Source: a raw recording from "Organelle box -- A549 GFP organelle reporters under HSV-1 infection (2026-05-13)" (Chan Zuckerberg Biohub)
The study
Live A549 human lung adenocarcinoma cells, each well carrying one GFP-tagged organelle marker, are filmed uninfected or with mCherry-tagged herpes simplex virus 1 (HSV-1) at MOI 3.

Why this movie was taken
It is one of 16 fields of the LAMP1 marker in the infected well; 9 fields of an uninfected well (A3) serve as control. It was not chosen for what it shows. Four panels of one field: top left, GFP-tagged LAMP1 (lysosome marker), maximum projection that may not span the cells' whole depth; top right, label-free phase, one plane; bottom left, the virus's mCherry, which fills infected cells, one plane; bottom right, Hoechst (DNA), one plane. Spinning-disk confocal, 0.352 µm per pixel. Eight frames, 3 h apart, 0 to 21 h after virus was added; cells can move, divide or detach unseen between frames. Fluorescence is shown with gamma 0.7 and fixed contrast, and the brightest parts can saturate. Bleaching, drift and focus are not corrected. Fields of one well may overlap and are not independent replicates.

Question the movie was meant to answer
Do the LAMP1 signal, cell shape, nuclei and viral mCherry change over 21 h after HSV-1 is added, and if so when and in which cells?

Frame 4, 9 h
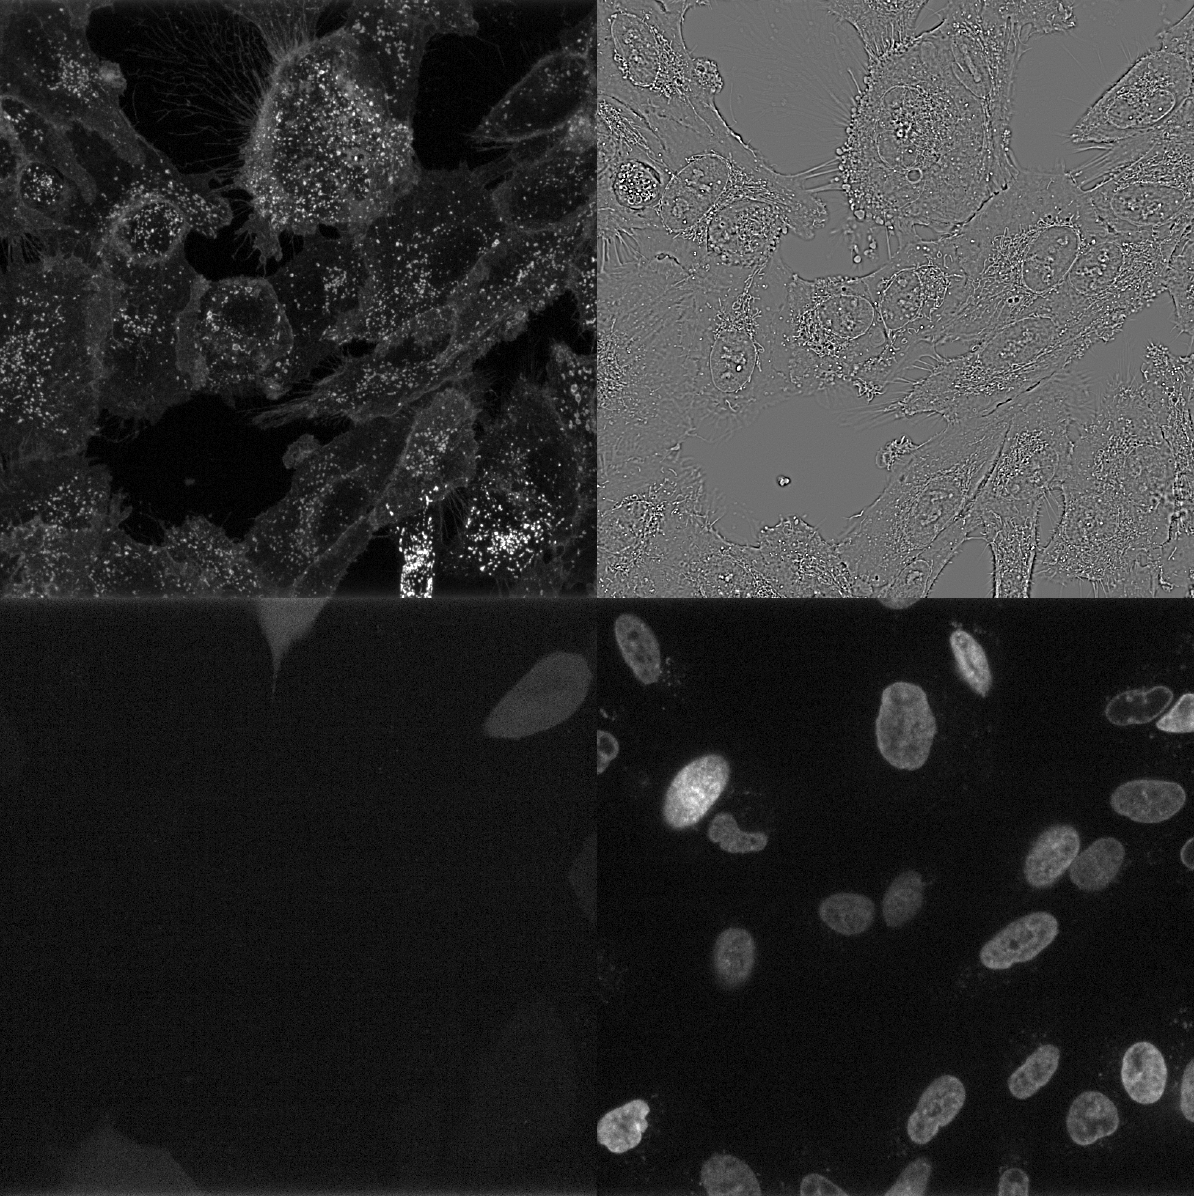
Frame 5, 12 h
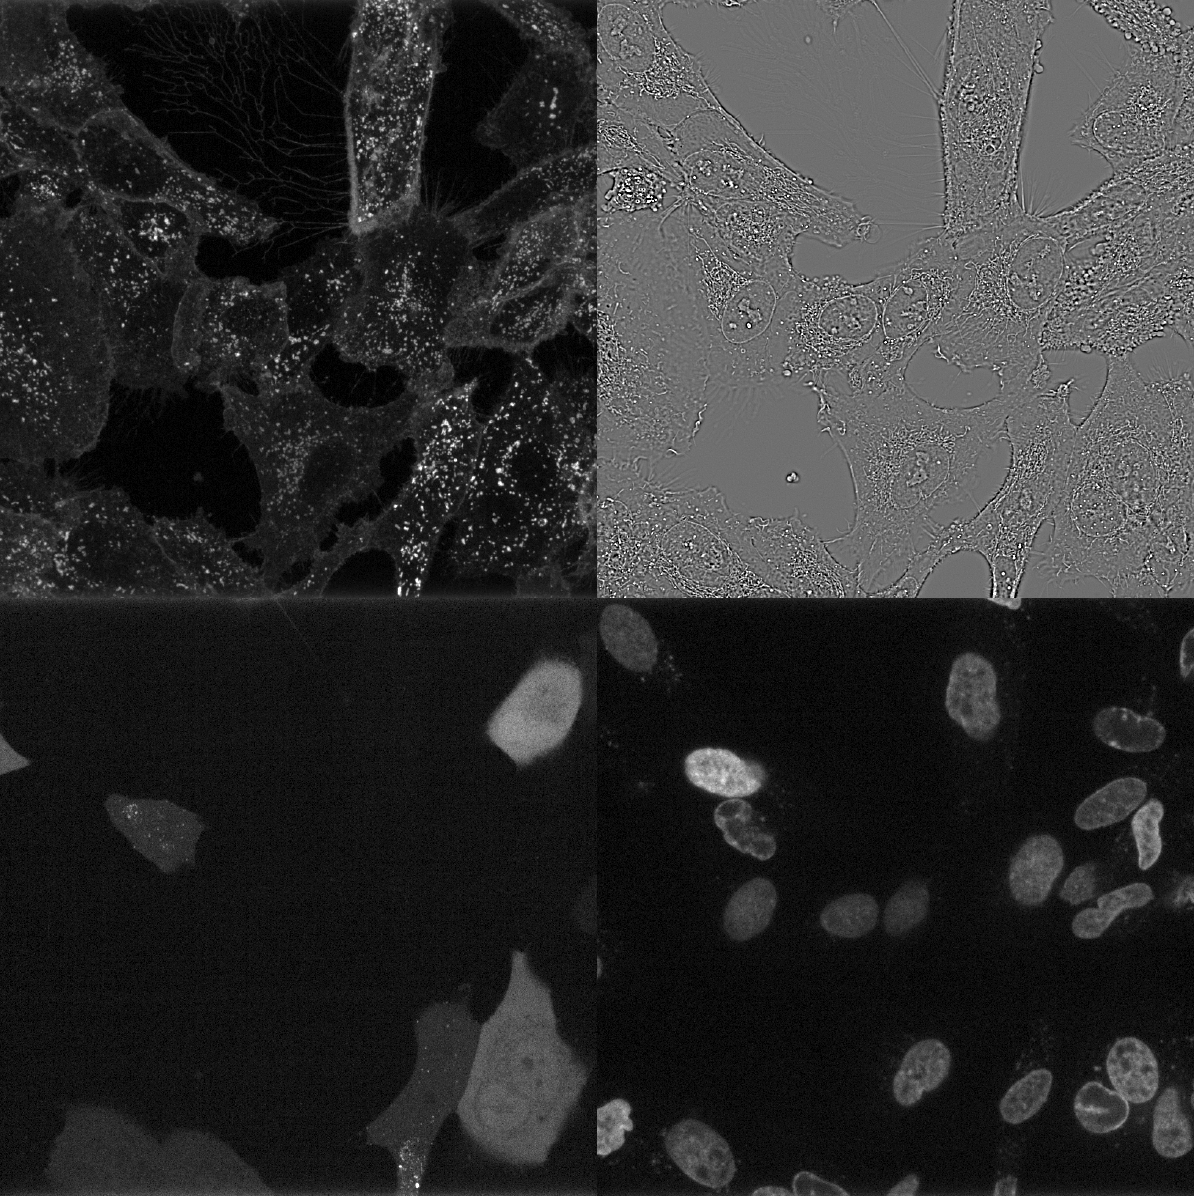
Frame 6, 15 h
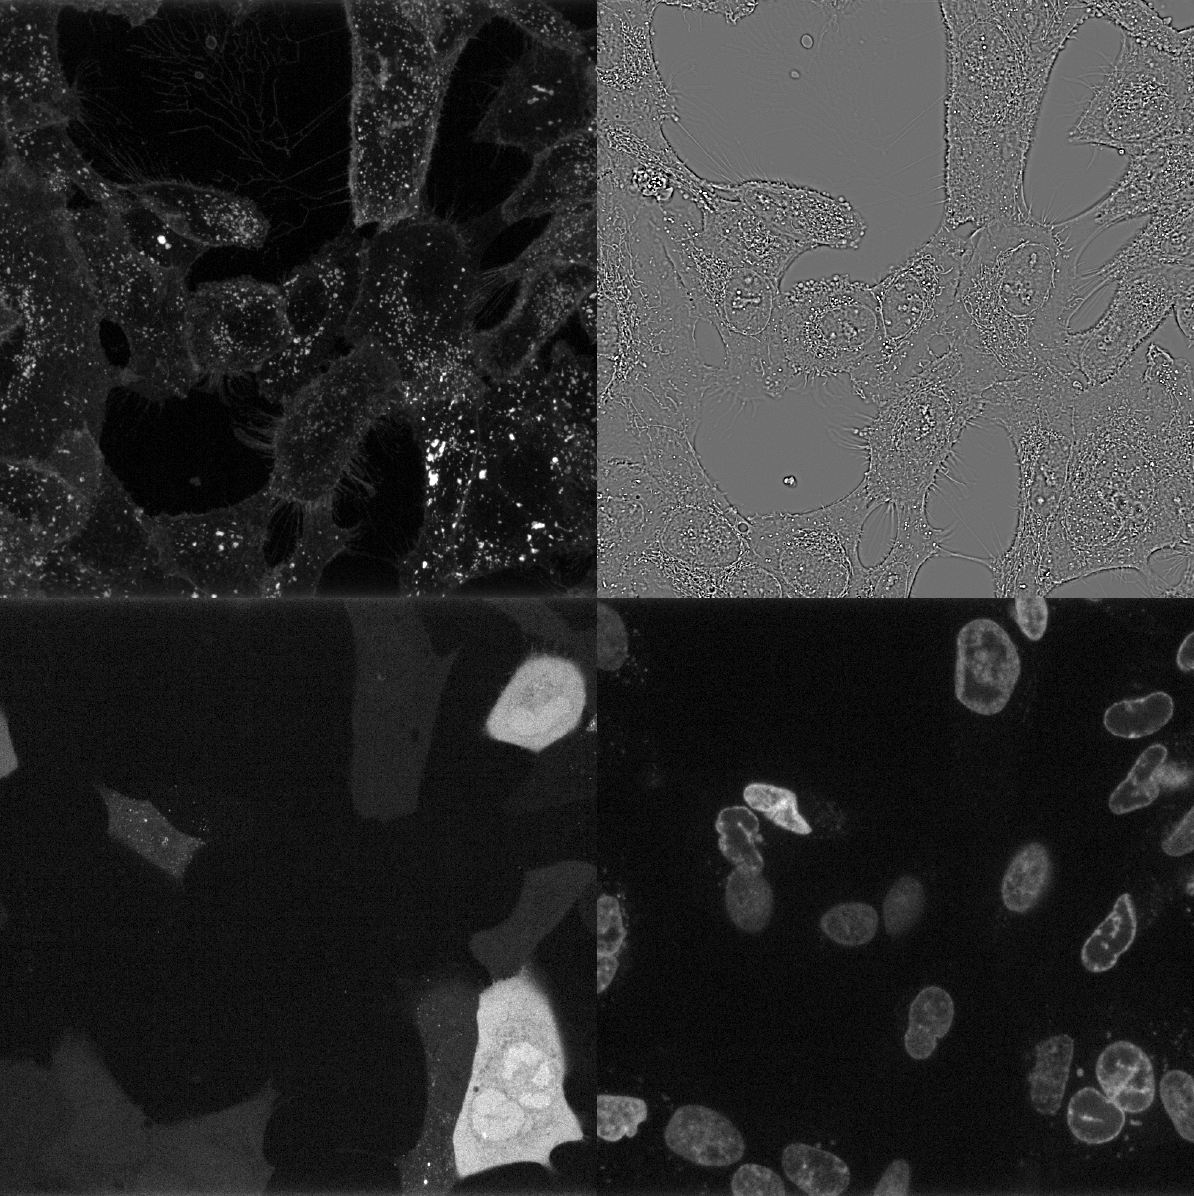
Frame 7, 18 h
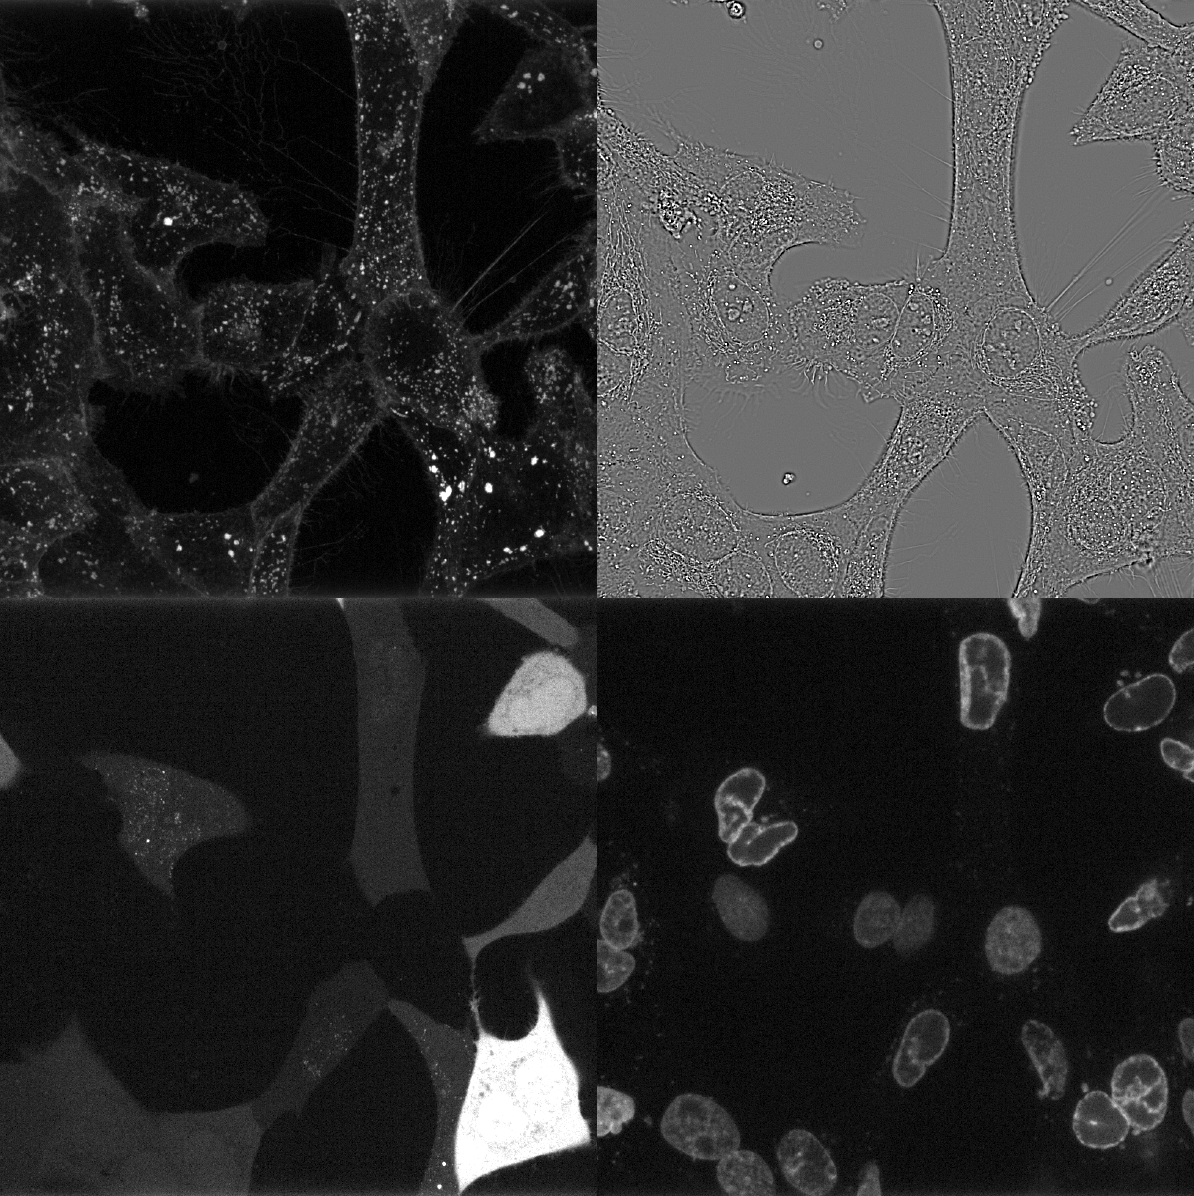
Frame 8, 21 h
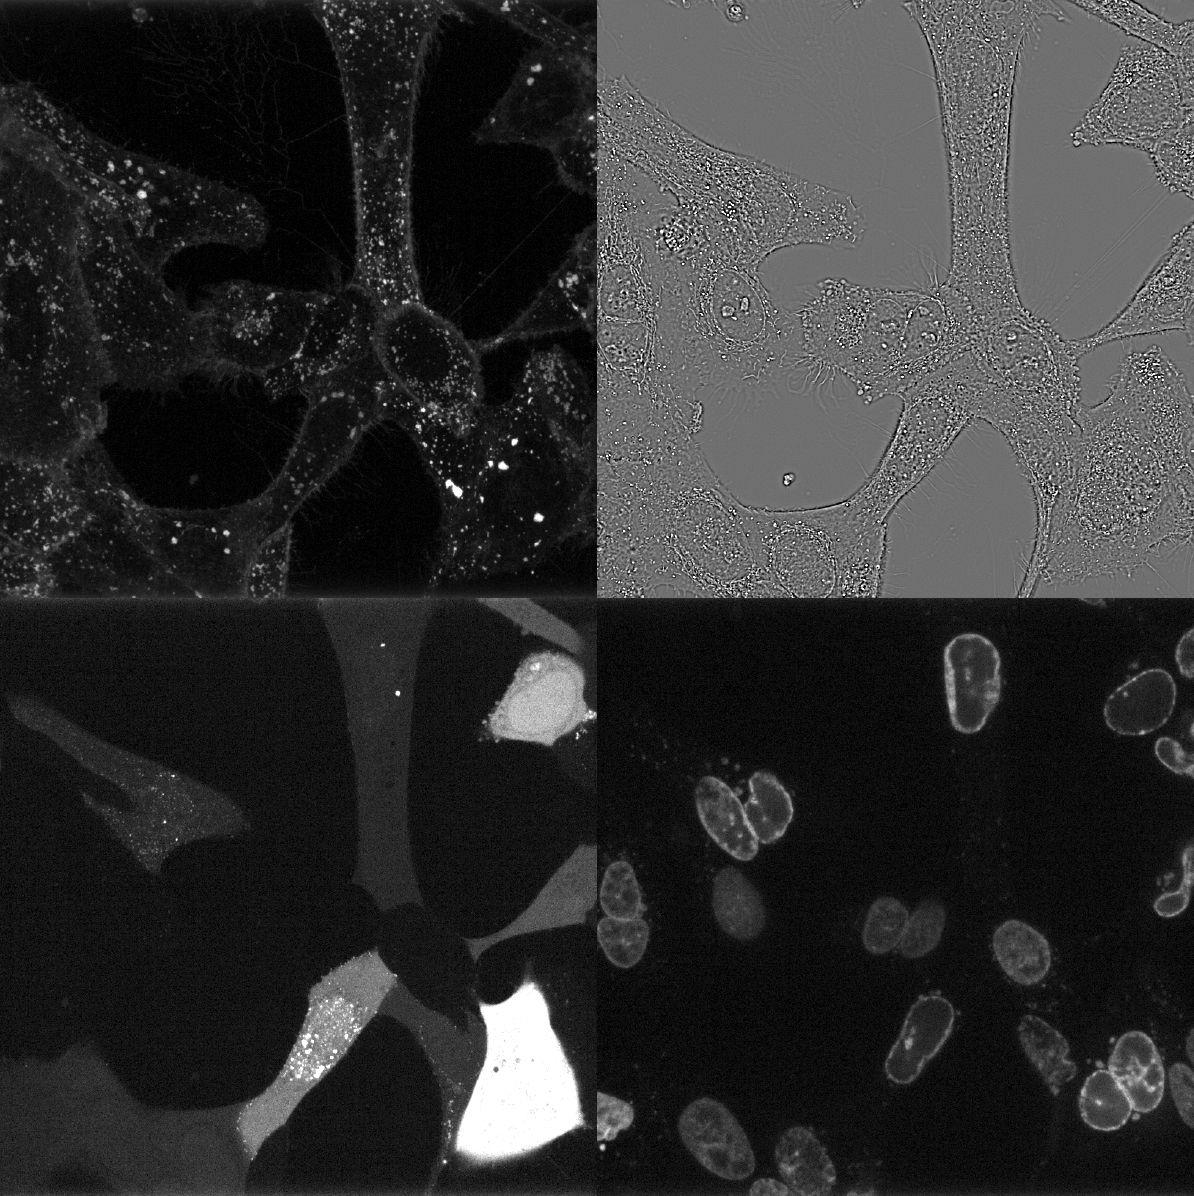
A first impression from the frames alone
Many bright mCherry foci form over one nucleus while cell-wide mCherry rises steeply. The frames show a faint cell with a few foci at 18 h become bright with many foci at 21 h. By the earlier measurement about 80% of foci area lies within the nuclear outline and away from LAMP1. The brightest cell at 15 h instead shows broad nuclear lobes, so the foci are not a simple result of high expression. Inference: they could be assemblies of a tagged viral protein, condensates, or misfolded reporter. The viral tag is not stated, so a free-mCherry reading would be hard to reconcile with discrete foci.

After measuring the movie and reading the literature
Viral red protein clusters inside infected cell nuclei
In a minority of herpes-infected cells (6 of 43 red nuclei at 21 h) the virus's red label gathers into many small bright dots over the nucleus; published viruses with a labelled capsid protein look like this, but this archive does not say what its label is attached to.

The mechanism is untested: the record does not name the tag, and one mCherry plane cannot prove that spots lie inside rather than above the nucleus. What is seen is firm. One cell with a bilobed nucleus has mCherry at background at 12 and 15 h. By 18 h it is faintly red with 25 spots over the nucleus and 1 in the surrounding ring; at 21 h the counts are 59 and 19, while diffuse mCherry has risen about 12-fold in the nucleus and 22-fold in the cytoplasm. The reader's 80% is right for excess light and roughly for area (74.5%), but only 66 of 112 spots in the whole cell are nuclear; the rest are mostly fainter cytoplasmic and edge dots.

It is a minority pattern. Across four infected fields of one well, 9 of 43 red nuclei at 21 h have at least five foci. Six of those nine are significantly nucleus-enriched; three are not. They occur in 3 of 4 fields. None of 41 control nuclei at 21 h has more than one spot.

In the target cell foci appear as Hoechst moves to the nuclear rim (0.70 at 12 h, 1.73 at 18 h). This does not generalise into a rule: all six enriched nuclei are marginated, but so are 20 of 34 focus-free red nuclei, and the groups do not differ (p=0.45). Foci also do not follow level. Injected 18 h foci would be detected in focus-free nuclei up to about 0.18; brighter cells cannot be judged. In the target, spots do not follow LAMP1 or phase granules.

Could processing make this? The mCherry is a single plane, not projected, with fixed contrast, so projection or averaging cannot create the spots; controls share the display. Saturation (269 pixels) hides the true brightness of the largest. The LAMP1 comparison uses a projection that may miss depth. Three-hour frames hide the order of events.

The best explanation, about 60% and inferred, is a tagged structural protein such as VP26 gathering as capsids or capsid-protein aggregates. PMC8673650 shows VP26-mCherry concentrated in chromatin-empty nuclear regions, and PMC3432071 shows single, grainy and aggregate VP26 nuclei. Against it, the record says mCherry fills cells, and 34 of 43 red nuclei lack foci. What remains new is only that two-pattern mixture, which a mixed stock, focus or stage could explain. Looking up the virus construct comes first.

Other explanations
(1) Another tagged viral protein or a condensate in the nucleus (about 15%): fits place, identity untested. (2) Aggregated free or NLS-tagged mCherry (about 13%): fits 'fills infected cells' and the 34 of 43 focus-free nuclei; such reporter viruses exist. Against: foci already present at diffuse level 0.036 and lacking in many brighter cells. (3) Vesicles, autophagosomes or lysosomes above or below the nucleus (about 10%): against, 25 vs 1 spots nucleus/ring at 18 h and no LAMP1 excess; LAMP1-negative vesicles and z-overlap are not excluded. (4) Noise, bleed-through, autofluorescence or display scaling (<2%): 0 of 41 control nuclei; none in the same nucleus at 12 h and one edge spot at 15 h. (5) A mixed stock of fused and unfused mCherry could explain the two cell patterns and is compatible with the leading explanation; untested.

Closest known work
Nearest: PMC8673650 (opened): HSV-1 VP26-mCherry, Hoechst, spinning disk, live Vero cells at 4, 8, 12 h; capsid density 2.6-3.9x higher in chromatin-empty regions. Same: fluorophore, DNA dye, place, chromatin state. Differs: known tag, Vero, 130 nm pixels. Left as new: only the following of one A549 cell through onset and the unexplained mixture of focus-bearing and smooth cells. PMC3432071 (opened): tagged VP26 gives single, grainy or aggregate nuclei; aggregates contain VP5, VP26, pUL17, pUL25, often no capsids; depends on tag, cell type, time. Differs: fixed Vero, other FPs. PMC4664988 (opened): review; 'assemblons' also occur in wild-type infection, and FP-VP26 expression level and dimerisation promote them. PMC5671993 (opened): CMV-mCherry-NLS reporter, variable onset between cells. PMC8123221 (abstract only): ICP4 condensates. PMC5473834 and PMC6832731 (abstracts only): chromatin marginalisation.

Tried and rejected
Overlap of nuclear spots with LAMP1, phase or Hoechst against shifted positions: no excess. Foci as a simple result of high mCherry: rejected up to about 0.18 by injection; not testable in very bright or saturated cells. Margination as the switch for foci: not supported. A first rim/centre measure gave 4 of 18 marginated nuclei with foci but fails where nuclei touch; a ray-based measure gives 7/9 vs 20/34, p=0.45. Spots at 0 h as incoming particles: infected 21-54, controls 20-23, too weak. Pooled infected nuclei have spot density only 2.0 vs 1.4 in the ring at 21 h, and 1.2 vs 1.0 at 18 h, and at 15 h it is lower in nuclei (0.74 vs 0.87), so nuclear bias belongs to some cells only. Focus-bearing nuclei without bias: main (460,453) and B_3_3 (466,446).

